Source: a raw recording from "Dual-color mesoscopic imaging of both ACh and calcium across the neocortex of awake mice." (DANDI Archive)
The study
The authors image acetylcholine (ACh) and neuronal calcium together across the dorsal neocortex of awake mice, head-fixed on a running wheel, while recording wheel speed, pupil and face. Sessions have no stimulus, drifting gratings or air puffs.

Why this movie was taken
The collection was made to relate ACh release over space and time to behavioural state and cortical activity. This is one unselected excerpt of a spontaneous session (adult C57BL/6J mouse grabAM07, no stimulus), so it may be uneventful. Left: ACh3.0, extracellular ACh. Right: simultaneous jRCaMP1b, neuronal calcium. Both were virally expressed and imaged through the intact skull; single cells are not resolved. Each panel shows both hemispheres, anterior up (possibly rotated or mirrored), as haemodynamically corrected dF/F, brighter is higher; midline and surroundings are masked. Grey ranges: ACh -1.1 to +0.8%, calcium -1.8 to +2.8%. 200 frames cover 0 to 59.7 s, about 0.3 s apart, each averaging three 10 Hz frames, filtered and smoothed. No scale recorded; no added motion or bleaching correction. Locomotion: before the start to 8.5 s, 14.9-28.6, 30.7-41.9 and 44.4-54.4 s.

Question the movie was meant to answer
Do the ACh and calcium signals change over the cortex during the minute, where and when, and is there any relation to locomotion or between the two signals?

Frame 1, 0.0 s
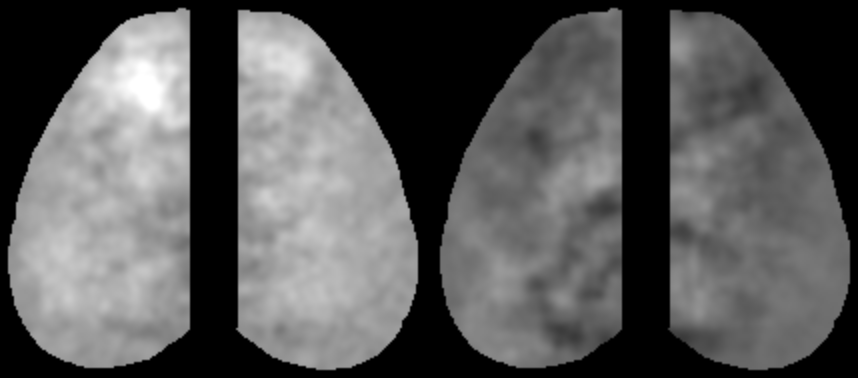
Cholinergic neurons of the basal forebrain send axons throughout the neocortex and release ACh, which acts on muscarinic and nicotinic receptors to change the excitability of pyramidal cells and interneurons. In other work on awake mice, these axons become more active with running, whisking and pupil dilation. Here ACh3.0, a fluorescent sensor built on a muscarinic receptor, reports extracellular ACh at the cell surface, while jRCaMP1b reports calcium entering active neurons, pooled over many cells and their neuropil. The recording asks whether ACh rises everywhere at once or region by region as the mouse starts and stops running, and whether cortical activity follows it.

The mouse is already running, so this is an ongoing aroused state with no resting baseline before it. ACh sits modestly above its zero level over most of both hemispheres and is highest in a frontal patch, probably secondary motor cortex, in one hemisphere; the matching area opposite is only mildly raised. Neuronal calcium is near or slightly below zero, patchy, and a little higher in medial cortex midway along the hemispheres, with no calcium peak matching the frontal ACh patch. That one-sided patch could be local release, but uneven sensor expression or residual haemodynamic signal could also contribute, and one frame cannot decide.

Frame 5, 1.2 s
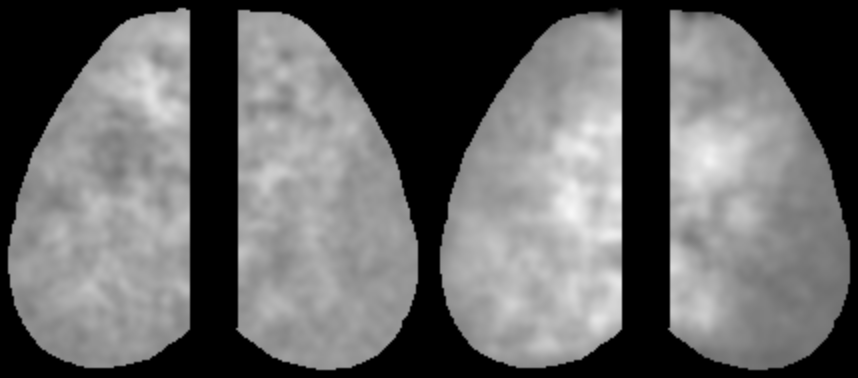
Cortical neurons enter a broad burst of activity while the mouse keeps running, so no running onset or offset explains it. Calcium rises first near the midline of posterior cortex, probably retrosplenial, in the hemisphere opposite the frontal ACh patch. It is clear there by 0.6 s, then medial cortex further forward joins in both hemispheres by 0.9 s. By 1.2 s calcium is well above zero along most of the medial cortex on both sides, while the lateral cortex of the hemisphere that led stays low. Long-range corticocortical and callosal connections, or shared thalamic drive, could recruit these areas this quickly, although jRCaMP1b is slow and blurs the true order.

ACh does not rise above its starting level with it. In central and posterior cortex it falls to about 0.2% below zero by 0.6-0.9 s, then climbs back to about zero as calcium peaks at 1.2 s. The frontal patch persists to 0.9 s before weakening, which makes single-frame noise unlikely but leaves its origin open. The two signals therefore differ strongly in size and place within one running bout, although that last small upward step is shared.

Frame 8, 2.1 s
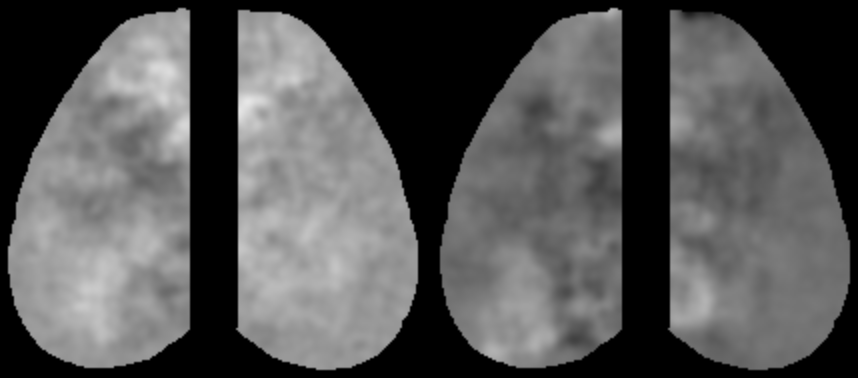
The cortical burst ends while the mouse is still running, so locomotion alone does not sustain it. Calcium is still high along medial cortex at 1.5 s, then drops to near or slightly below zero over most of both hemispheres by 2.1 s. With jRCaMP1b's slow decay, much of the extra firing had probably stopped earlier. The fall is uneven: activity lingers in paired spots beside the midline in frontal cortex, in retrosplenial cortex of the hemisphere that led, and in posterior, probably visual, cortex opposite.

As calcium falls, ACh recovers regionally. By 1.8 s it is raised in medial frontal cortex of both hemispheres and more weakly in that posterior area, and the frontal rise persists at 2.1 s. The newly bilateral frontal signal makes uneven expression a poorer explanation on its own. The lasting ACh and calcium spots partly overlap, which could mean cholinergic input is helping to hold local activity, but shared residual haemodynamics could also produce it.

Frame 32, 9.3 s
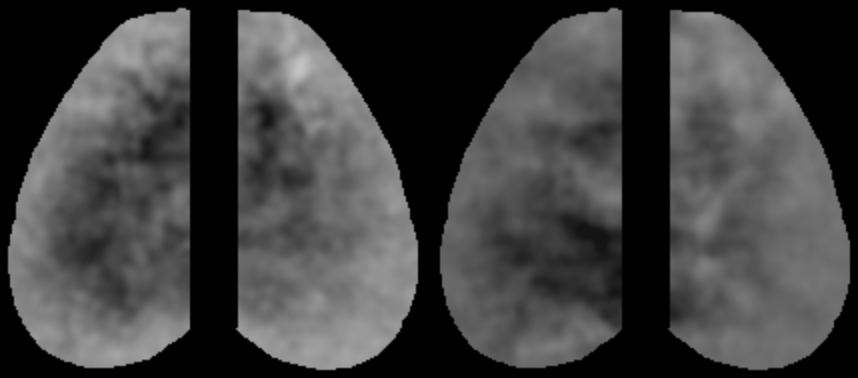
Cholinergic tone falls across much of the cortex around the end of running, consistent with the mouse leaving an aroused state. The fall starts in posterior cortex: from 6.9 s ACh is raised frontally on both sides but below zero posteriorly, and at 7.8 s both ACh and neuronal calcium are deeply low in posterior-medial cortex. The mouse is still running then but slowing, with mean wheel speed down from 10.9 cm/s at 3-6 s to 4.4 at 6-9 s. Frontal ACh holds until 8.7 s. By 9.3 s, 0.8 s after the stop, ACh is well below zero through medial and central cortex on both sides, with lateral and posterior margins near zero. Basal forebrain axons have probably reduced release, letting acetylcholinesterase clear ACh, although one offset cannot establish the link and residual haemodynamics could contribute, especially where both signals sank together.

During the run, calcium bursts recur: one peaks in central cortex at 5.4 s and in probable visual cortex at 6.0 s, and another starts abruptly at 8.1 s, mainly in central, probably sensorimotor, cortex. Both are strongest in the hemisphere of the first ACh patch. By 9.3 s calcium is low too, most deeply in posterior-medial cortex of that hemisphere. Frontal ACh at 6.9 s has no matching calcium peak, weakening the idea that it holds local activity.

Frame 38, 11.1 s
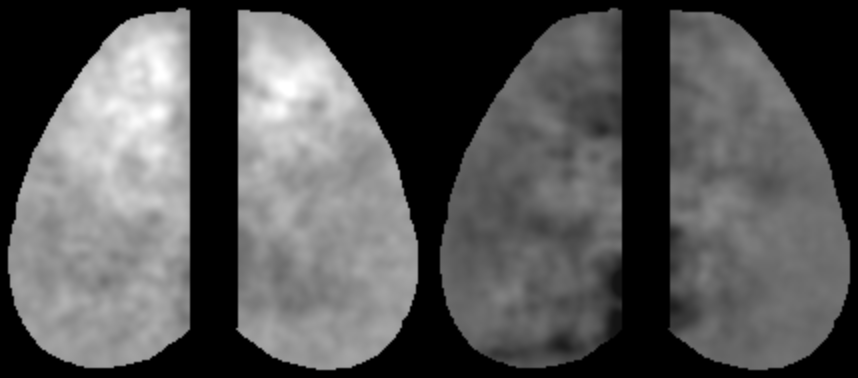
Frontal ACh sinks for about two seconds after running stops and then rebounds sharply. ACh keeps falling in medial frontal cortex, below the displayed minimum from 9.6 s, most widely in the hemisphere of the first ACh patch, where the trough is deepest at 10.2 s. A decline over about 1.5 s fits cholinergic axons, whose activity falls over 1-2 s when facial movement ends (PMC10238096). Recovery begins in posterior and lateral cortex by 10.5 s, while that frontal core stays low. Frontal ACh then climbs steeply, and by 11.1 s it is well above zero on both sides, with posterior cortex near zero.

The mouse is still, so locomotion does not explain this rise; basal forebrain axons may be firing with whisking or a brief arousal, which in other work can raise ACh without running. The speed argues against slow haemodynamics alone, although movement or correction error remains possible.

Neuronal calcium shows no burst above zero. Its medial trough, deepest around 9.9 s, refills toward zero in central cortex in step with the ACh rise, while medial frontal and posterior-medial cortex stay low, so the ACh rebound has not yet brought broad cortical activation.

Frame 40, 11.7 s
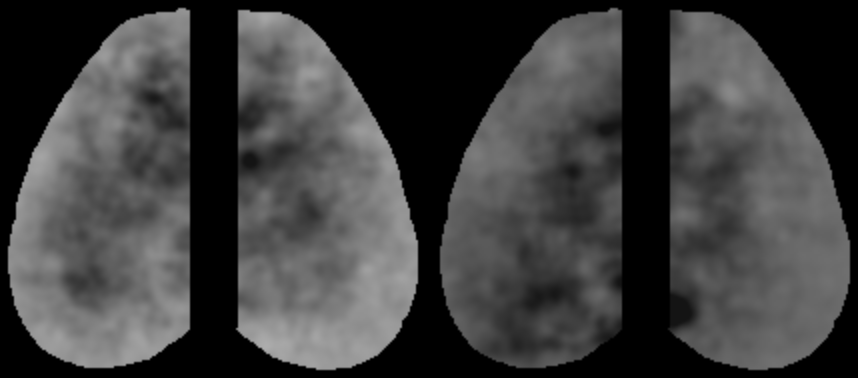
The frontal ACh rebound ends within a second while the mouse stays still, so cortical cholinergic tone is swinging rather than returning to a steady level. At 11.4 s ACh is still raised frontally but weaker, with the earlier decline in one hemisphere. By 11.7 s it has dropped well below zero through medial frontal and central cortex on both sides, while the lateral and posterior margins stay near zero. The post-run state looks more like low tone interrupted by a brief pulse.

Neuronal calcium falls over the same last step in central and posterior cortex of both hemispheres, while medial frontal calcium was already low and barely changes. The pulse was therefore not followed by activation. Reduced basal forebrain drive could lower both signals. However, clearance and sensor unbinding may be too slow to explain such an abrupt ACh fall, so residual haemodynamics or movement is a plausible contributor, particularly in central cortex where both signals drop together.

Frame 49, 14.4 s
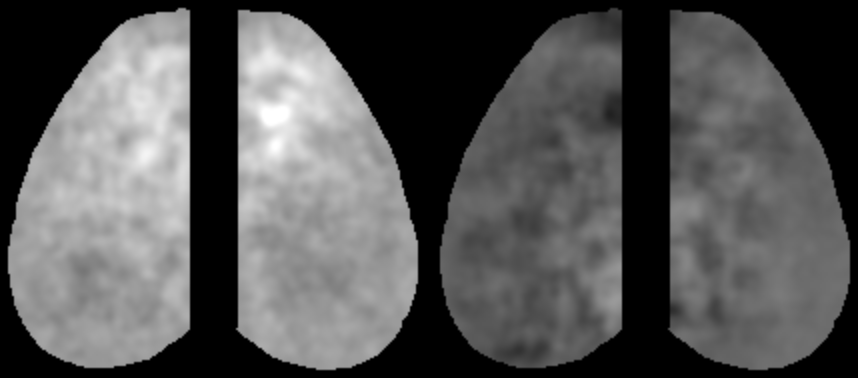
Cholinergic tone keeps swinging while the mouse stands still, then climbs just before the next run. Medial frontal and central ACh falls below the displayed minimum on both sides at 12.0 s and recovers to around zero over most of the cortex by 12.6 s and frontally by 12.9 s. It sinks again from 13.5 to 14.1 s, then rises by about 1% within one 0.3 s step. At 14.4 s it is clearly above zero frontally on both sides, strongest in one hemisphere, with posterior cortex near zero. Frontal rises thus recur about every 1.5-2 s, at 11.1, 12.9 and 14.4 s.

Running begins at 14.9 s, so the last rise leads it. In other work cholinergic axons also become more active before walking starts (PMC5105162). Basal forebrain axons may be firing with arousal before movement, but the 11.1 s rise was not followed by running, and the pupil, averaged over 3 s, is smaller at 12-15 s than at 9-12 s, giving no sign of sustained arousal.

Neuronal calcium shares both medial troughs, then returns only to about zero, slightly higher in posterior-medial cortex. Shared slow changes in cortical state could couple the dips, though movement or correction error could too; the frontal ACh peak lacks a calcium counterpart.

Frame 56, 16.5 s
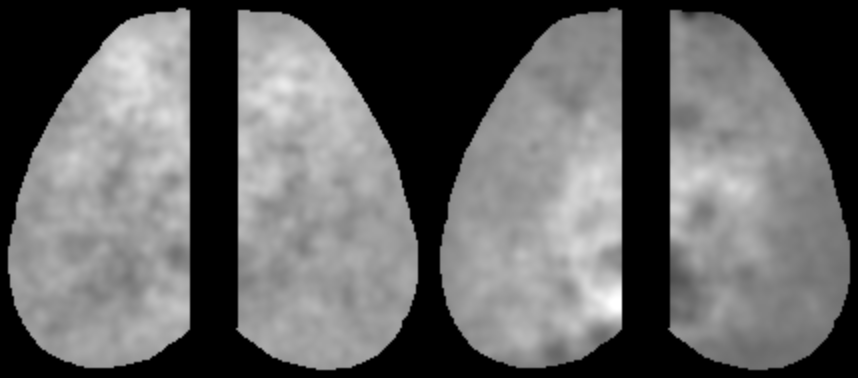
Running onset brings the clearest sequence so far: a frontal ACh pulse, then broad cortical activation. ACh peaks at 14.7 s across frontal cortex on both sides, just before running starts at 14.9 s. By 15.3-15.6 s it has fallen to less than half and shrunk to medial frontal patches. At 16.5 s frontal ACh is still modestly above zero, so running keeps it clear of the resting troughs without holding the peak.

Neuronal calcium instead dips at 15.0 s, mainly in posterior cortex of one hemisphere. By 15.6 s it has jumped well above zero there, and central-medial cortex is active on both sides. After a brief sag, activity at 16.5 s is concentrated toward the midline, brightest in probable retrosplenial cortex of that hemisphere. The other hemisphere's lateral cortex barely changes, perhaps from weaker jRCaMP1b expression.

Opposite signal directions argue against one shared artefact, though onset movement could contribute. ACh may prime cortex, but calcium peaks posteriorly, and in visual cortex activating cholinergic axons alone did not drive neurons (PMC11281783), so thalamic, noradrenergic or self-motion input is at least as likely.

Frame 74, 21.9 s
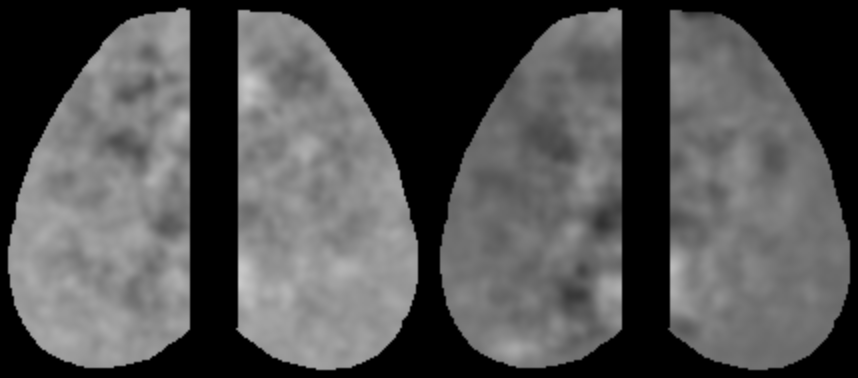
Cortical neurons keep firing in brief, bilateral bursts during the run, so locomotion accompanies repeated activation rather than holding the cortex at a steady level. The onset burst is largest at 16.8 s, through central and probable retrosplenial cortex, with ACh also raised through medial and central cortex. Calcium then weakens unevenly by 17.4 s, rises again along medial cortex on both sides at 18.3 s, falls to or below zero by 19.5-20.4 s and returns at 21.0 s. This last burst is centred in mid-medial, possibly sensorimotor, cortex and is brightest in the hemisphere opposite the first ACh patch. By 21.9 s it has gone. Callosal coupling or shared thalamic input could synchronise the two sides.

ACh mostly stays near or slightly above zero, without the broad, deep troughs seen at rest, so running may limit those drops. Frontal ACh recurs at 18.0-18.3, 19.8-20.1 and 20.7 s, first mainly in the original hemisphere and then strongly on both sides, and falls below zero by 21.6 s. The pulses at 18.0 and 20.7 s come one frame before a calcium burst, but the one at 19.8-20.1 s has none, so frontal ACh alone does not predict activation. Paired probable retrosplenial spots at 19.2 s appear in both signals, which could be shared local drive or residual haemodynamics.

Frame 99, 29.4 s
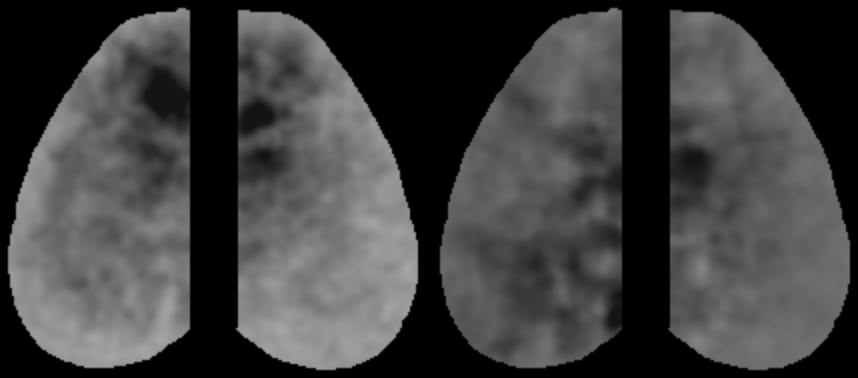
Running ends with another abrupt frontal loss of ACh signal, but posterior cortex quietens first, as it did at the first stop. While the mouse runs, ACh is high in frontal cortex of both hemispheres at 24.3 s. At 25.8 s it is modestly raised through medial, central and posterior cortex instead, so ACh rises here are not only frontal. From 26.4 s it is below zero in posterior and probable retrosplenial cortex, and at 27.3 s neuronal calcium drops deeply through posterior and central cortex of one hemisphere. The mouse is probably slowing, as mean wheel speed falls from 11.2 cm/s at 24-27 s to 1.4 at 27-30 s. At 28.2 s ACh is high again frontally, mainly in one hemisphere. It drops below zero by 28.8 s, 0.2 s after running stops, and by 29.4 s medial frontal ACh is below the displayed minimum on both sides, with posterior cortex near zero.

A frontal fall within a second of both stops strengthens a link between stopping and reduced basal forebrain output, but similar troughs recurred at rest, and postural movement at the stop could contribute.

Calcium rises only modestly, in probable visual cortex of one hemisphere at 25.2-25.8 s, so the broad ACh rise has no equally broad activation. At 29.4 s calcium is low near the midline and in one posterior hemisphere, only partly overlapping the ACh trough, so one shared artefact is unlikely to explain both.

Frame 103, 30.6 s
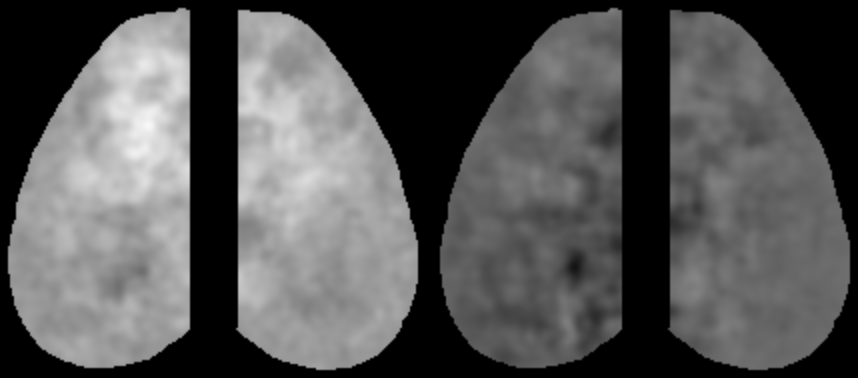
Frontal cortex again gains ACh just as a run begins, repeating the order seen before the 14.9 s onset. The post-run trough clears from central cortex first: at 30.0 s ACh is back near zero there, while small frontal cores stay low in both hemispheres and fade by 30.3 s. ACh then jumps within one frame to well above zero across frontal and central cortex at 30.6 s, more strongly in the hemisphere of the first patch, while posterior cortex stays near zero. Running starts at 30.7 s, so basal forebrain axons are probably responding to arousal or movement preparation. However, averaging and filtering make so short a lead uncertain, and early postural movement could contribute.

Neuronal calcium stays slightly below zero, lowest in shifting medial and posterior patches, so the cortex is not broadly activated as ACh climbs. This repeats the low calcium at the previous onset and argues against one artefact raising both signals.

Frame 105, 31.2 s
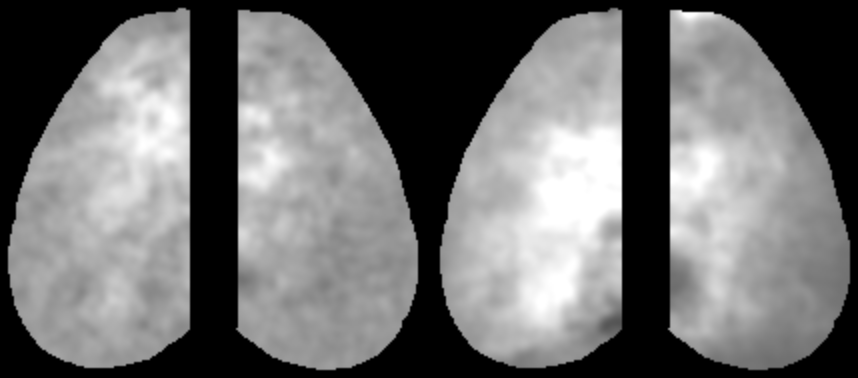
Cortical neurons fire in a broad burst within half a second of the run starting, repeating the first onset's sequence of frontal ACh pulse, then activation. ACh peaks at 30.9 s in frontal cortex of the hemisphere of the first patch, then weakens there by 31.2 s to smaller medial frontal patches on both sides while central ACh keeps rising.

Neuronal calcium rises modestly at 30.9 s, mainly in central-medial cortex, then exceeds the displayed maximum at 31.2 s through central, probably sensorimotor, and posterior, probably visual, cortex of that same hemisphere. The other hemisphere responds more weakly, mostly medially. Probable caudal retrosplenial cortex stays comparatively low on both sides. It was also low early in the first onset, before becoming one of the most active areas there at 16.5 s, so one early frame does not yet show that running recruits a different pattern.

The medial ACh patches only partly overlap the calcium burst. Repetition strengthens the case for basal forebrain arousal drive preceding activation, with ACh possibly priming cortex, but jRCaMP1b's slow rise could exaggerate the lag. Thalamic, noradrenergic and self-motion input could each drive the burst.

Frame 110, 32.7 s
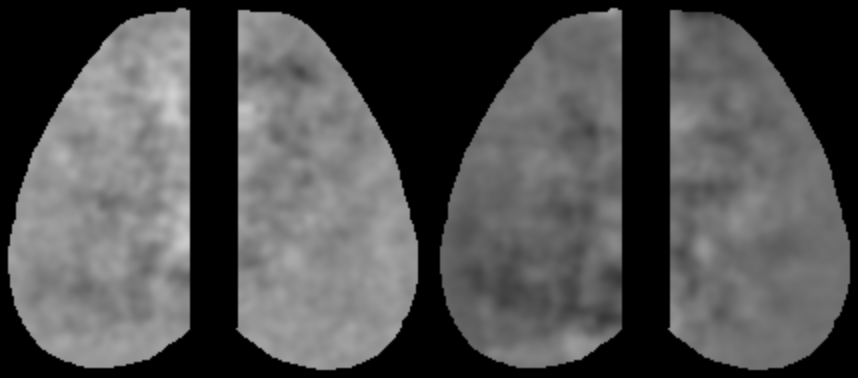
The cortical burst peaks and then ends within about a second while the mouse runs on, again marking a transient response near running onset. Neuronal calcium peaks at 31.5 s, extending further through probable visual cortex of the leading hemisphere and strengthening opposite. At 31.8 s it is still well above zero but separating into central-medial and posterior foci. It fades through 32.4 s, latest in medial cortex opposite, and by 32.7 s it is below zero in the leading hemisphere, deepest in posterior cortex. Inhibition or adaptation may follow the strongest firing, but filtering could exaggerate the undershoot.

ACh surges again at 31.5 s, strongly in medial frontal cortex opposite the first patch and, at the same time, more diffusely through central and posterior cortex of the leading hemisphere. A posterior spot stands out at 31.8 s, frontal ACh rises once more at 32.1 s, and most of the cortex is near or below zero by 32.7 s. The onset therefore brings more than one ACh pulse, and a later phase overlaps the calcium peak. Cortical activity could feed back onto cholinergic axons, or both could share arousal drive. The matching posterior spot at 31.8 s also leaves residual haemodynamics or signal crosstalk possible.

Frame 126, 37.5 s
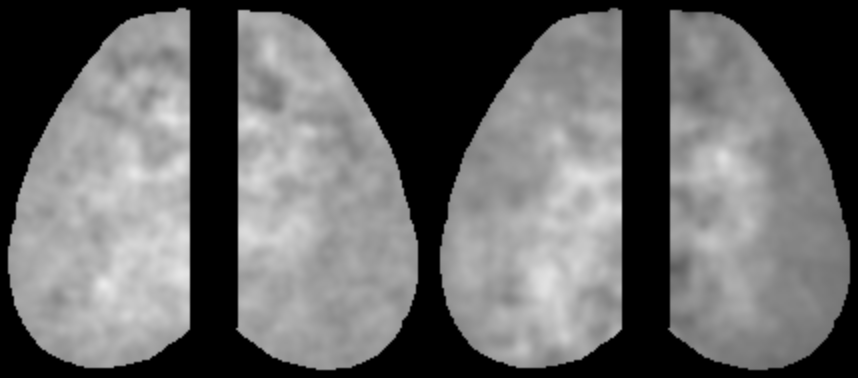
Frontal ACh and broader cortical activity partly alternate while the mouse keeps running. At 34.2 s ACh is raised in frontal cortex of the hemisphere of the first patch while calcium is near zero over much of the cortex. By 35.1 s that ACh has faded and probable visual cortex of the same hemisphere is active. At 36.6 s ACh is high frontally on both sides as calcium falls, lowest in posterior-medial cortex of that hemisphere. Frontal ACh peaks again at 37.2 s, when calcium is already rising, and by 37.5 s calcium is raised through central-medial cortex on both sides and posteriorly in that hemisphere.

An ACh pulse followed by activation is therefore not specific to running onset. Fluctuating arousal within the run could drive both signals in turn, but the order is loose: calcium bursts at 33.6 s and 36.0 s, the second through central and caudal midline cortex, have only modest frontal or midline ACh beside them, so a frontal pulse is probably not required. At 37.5 s ACh has also risen in central and posterior cortex, partly overlapping calcium as at 31.8 s; shared drive, residual haemodynamics or crosstalk could explain that.

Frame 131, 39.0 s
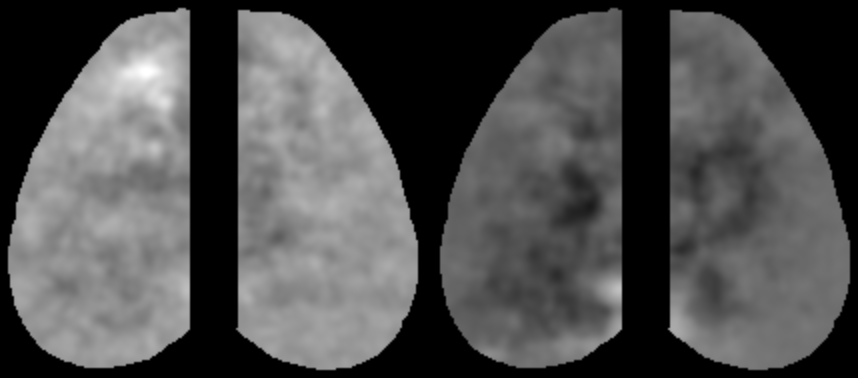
Cortical activation ends while the mouse keeps running, leaving only caudal midline cortex active. Neuronal calcium contracts to central-medial and posterior remnants by 38.1 s. At 39.0 s it is below zero through central-medial cortex on both sides and posterior cortex of the hemisphere of the first ACh patch. Probable caudal retrosplenial cortex stays active throughout the decline on that side and is raised on both sides by the end. Inhibition or adaptation may be quieting the other areas, with filtering deepening the trough.

ACh stays moderately raised in central and posterior cortex until about 38.1 s, outlasting much of the calcium. At 38.7 s it surges in a strip flanking the midline on both sides, then vanishes within 0.3 s as a frontal patch appears in the first-patch hemisphere. The strip borders the sagittal sinus, has no calcium counterpart and disappears faster than clearance and sensor unbinding would readily allow, so residual haemodynamics or movement probably contributes. The frontal patch again coincides with low calcium, repeating the alternation.

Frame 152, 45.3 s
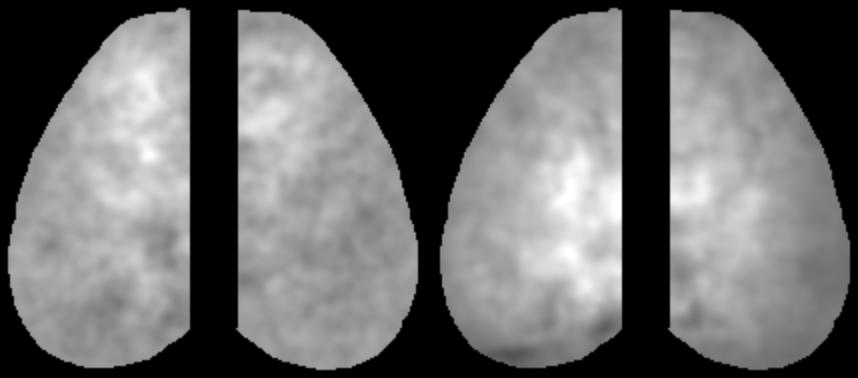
Cortical neurons again fire in a broad burst soon after running starts, and frontal ACh again rises first, although this time it is still in its trough as running begins. Within the preceding run, calcium recovers at 39.6-39.9 s, then falls as frontal ACh peaks at 40.8 s, mainly in the first-patch hemisphere. ACh and calcium both drop through central cortex at 41.1 s, before running stops at 41.9 s, so basal forebrain output may drop as arousal wanes rather than because movement ends. Frontal ACh falls below zero on both sides at 42.0 s and is lowest at 43.8 s, beneath the displayed minimum in the first-patch hemisphere.

It is still low at 44.4 s, jumps well above zero in the next frame and peaks at 45.0 s. Neuronal calcium, deepest at 43.5 s in central and posterior cortex, is back to only about zero centrally at 44.7-45.0 s and still below zero in visual cortex of the first-patch hemisphere. It then surges at 45.3 s through central and posterior-medial cortex on both sides, most strongly in that hemisphere. The ACh rise thus leads the burst by 0.3-0.6 s but follows the onset of running, so it cannot reflect only preparation to move. Shared arousal drive is likely; jRCaMP1b's slow rise and onset movement could contribute. The two peaks differ in time and place, which argues against a single artefact.

